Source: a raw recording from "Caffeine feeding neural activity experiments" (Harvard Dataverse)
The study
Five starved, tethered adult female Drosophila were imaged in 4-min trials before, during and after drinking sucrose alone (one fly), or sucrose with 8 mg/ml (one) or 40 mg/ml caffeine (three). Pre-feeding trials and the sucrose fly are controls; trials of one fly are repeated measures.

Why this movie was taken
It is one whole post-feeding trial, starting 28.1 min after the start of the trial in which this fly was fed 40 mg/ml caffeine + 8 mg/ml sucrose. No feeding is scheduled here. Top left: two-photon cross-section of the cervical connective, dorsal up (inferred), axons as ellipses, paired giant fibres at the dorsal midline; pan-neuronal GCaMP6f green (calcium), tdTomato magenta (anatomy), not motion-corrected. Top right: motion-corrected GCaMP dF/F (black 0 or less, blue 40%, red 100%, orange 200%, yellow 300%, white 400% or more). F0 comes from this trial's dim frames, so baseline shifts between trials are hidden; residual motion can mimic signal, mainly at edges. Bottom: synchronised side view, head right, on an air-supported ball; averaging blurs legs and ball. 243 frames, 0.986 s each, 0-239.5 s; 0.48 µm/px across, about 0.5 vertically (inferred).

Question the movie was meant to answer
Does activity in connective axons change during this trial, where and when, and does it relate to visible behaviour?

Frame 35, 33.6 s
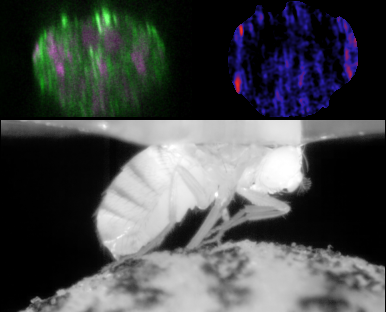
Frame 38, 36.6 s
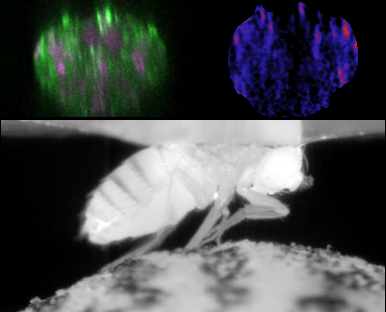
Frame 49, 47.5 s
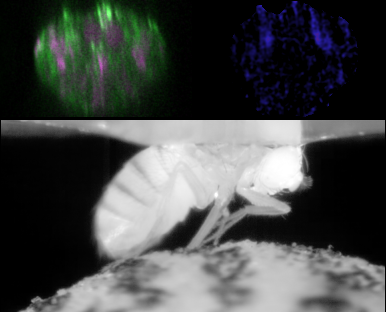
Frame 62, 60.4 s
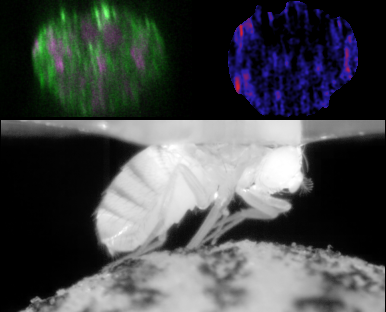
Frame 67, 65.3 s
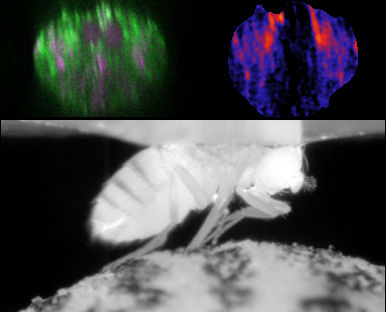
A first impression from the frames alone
Axon groups are recruited in a repeated order over seconds, from the lateral margins to bands beside the giant fibres. Seen: both lateral margins brighten with the abdomen still low near 33, 60, 102, 125, 165 and 215 s. A lift follows within a few seconds, and the bands beside the giant fibres usually peak several seconds later (about 43, 67, 106, 134, 175-178 and 222 s). Lifts near 73 and 94 s lacked a clear margin phase and recruited little. Known: axonal conduction takes milliseconds, so it cannot explain this delay. Inference: separate populations share a slow drive, such as a neuromodulatory, visceral or drug-altered state, and the margin phase predicts a full episode rather than any lift. Margin events often coincide with submicrometre shifts, so the first step is less secure than the band step.

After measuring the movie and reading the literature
Neck nerve axons light up outside first, repeatedly
In one four-minute recording of one fly about half an hour after a large caffeine meal, the neck nerve widened briefly seven times while axons at its ventral midline brightened, and six of those seven times two stripes beside the giant fibres brightened strongly several seconds later; the matching glow at the nerve's edges is partly explained by the movement.

Limits first. This is one trial of one fly; no other high-caffeine fly and no pre-feeding trial could be opened. The margin step, the reader's headline, is the weakest part: after motion regression it exceeds the non-event 95th percentile in only 2 of 7 events on the left and 3 of 7 on the right.

What remains is a real sequence. Using the anatomical tdTomato channel alone, the connective widens briefly (0.5-1.1%) at seven times, with no reference to calcium. Axons of the ventral midline brighten in GCaMP/tdTomato ratio at 7 of 7, and at 6 of 7 after motion regression. Bands beside the giant fibres then rise in 6 of 7, on average more than in any of 234 circular shifts. Among the six events the reader listed, bands half-rise 3-9 s after the margins in 6 of 6 (mean-lag p=0.013), but the lag is no more regular than shuffled (p=0.22). The early and late maps are anticorrelated (r=-0.48), so different regions are involved.

The event is neither sufficient nor necessary for a full episode: none followed the 3.9 s event, and 3 of 9 band peaks lacked a recent event. In those three, margins still rose 2-7 s before bands, so the order may belong to band episodes generally.

Leg and head motion at events exceed all shifts, but ball motion does not clearly (p=0.06), abdominal motion energy is below average, and abdominal lift follows only 5 of 7. Two postural phases with different axon groups is my preferred account (0.45); axon identity and cause were not tested. Neither was the reader's slow neuromodulatory or visceral drive. In four movies of two flies (sucrose, low caffeine), bands reached 0.17-0.25 dF/F against 1.24 here and were synchronous with the midline. Dose, individual and movement state are confounded, and a dim-frame F0 may compress values in restless flies.

Processing could contribute: one-second averaging can smear movement into edge brightening, and single-plane imaging allows axial motion. Neither readily produces a delay of several seconds in interior bands whose tdTomato changes little.

The nearest paper opened is the source study, PMC9411199: high caffeine evokes waves, sometimes several, running dorsomedial, dorsolateral, ventral, then giant fibres. What is left as new is the different order, the low giant-fibre signal, and the coincident widening and posture. PMC9605690 already places behaviour-specific descending axons in similar regions. Source figures were unavailable, so this trial may be plotted there. I score it a new case of a known kind.

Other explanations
1. First step is motion artefact, bands genuine. For: widening at 7/7 events from tdTomato alone; raw left-margin jumps shrink by about half in most events; regressed margin survives in only 2/7 and 3/7. Against: little tdTomato change; interior midline-ventral signal survives regression 6/7; a ~4 px vertical step at 38-43 s gave no midline-ventral rise. Not excluded: GCaMP-bright, tdTomato-dim structures moving into the plane. Regression may also remove real activity that is locked to motion. Margins mostly artefact 0.35; midline-ventral artefact 0.15.
2. Small version of the published drug-induced wave, by internal calcium release or firing. For: same dose, near the published time, bilateral, large. Against: different regional order, giant fibres stay at ~0.2, lifts accompany the bands. 0.2.
3. Slow shared neuromodulatory or visceral drive (reader's inference): compatible, no test available. 0.15.
4. Independent fluctuations that coincide: 0/234 shifts for the band rise argues against, but it is one trial and lags are not tight. 0.05.
(Probabilities overlap: 1 concerns only the first step.)

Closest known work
Nearest: PMC9411199 (opened). Same dataset and preparation; repeated, regionally ordered waves after high caffeine. Left as new: the order (margin/midline-ventral before dorsal paramedian bands, giant fibres low), the coincident connective widening, and the accompanying posture sequence, in one trial.
PMC9605690 (opened, passages): same cross-section, descending neurons; walking axons throughout dorsal connective, head-grooming ventral, rest-encoding near giant fibres and at lateral extremities. Same positions can be behaviour-specific; no caffeine and no such sequence described in the passages read.
PMC10076225 (opened, passages): ascending axons encode behavioural states; excluded lines with major abdominal-ganglion innervation; no such sequence in the passages read.
PMC6197219 (opened, passages): tissue deformation during behaviour; supports the motion caveat.
PMC2944847 (not opened; search abstract only): ventral abdominal contractions move haemolymph in mosquitoes; a lead for the widening.

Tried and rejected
Rejected: pure translation (the fit shows widening); pure edge artefact for the whole first phase (interior midline-ventral signal survives); return from quiet troughs (matched low-band frames do not rise similarly); precisely timed lag (SD p=0.22). Ordinary walking pattern for phase 1 is not supported (r<=0.40; vertically flipped maps reach 0.17). My earlier event tests used six events and left out the one at 3.9 s; I reran them with all seven tdTomato-defined events.
Tests needed but not possible: other high-caffeine flies and this fly's pre-feeding trials (not in the list); full-rate stacks; identified axon lines.
Processing: 16-scan averaging to ~1 s can smear a movement into edge brightening and hides order below 1 s, but cannot create a 3-9 s lag. The colour decoding is approximate and clips negative dF/F; band results agree in raw-panel ratios. F0 affects size between movies, not order. Single-plane imaging leaves axial motion possible. The widening detector is not specific in walking flies, so event rates were not compared. Control abdomen segmentation jumped in other4 and was not used.

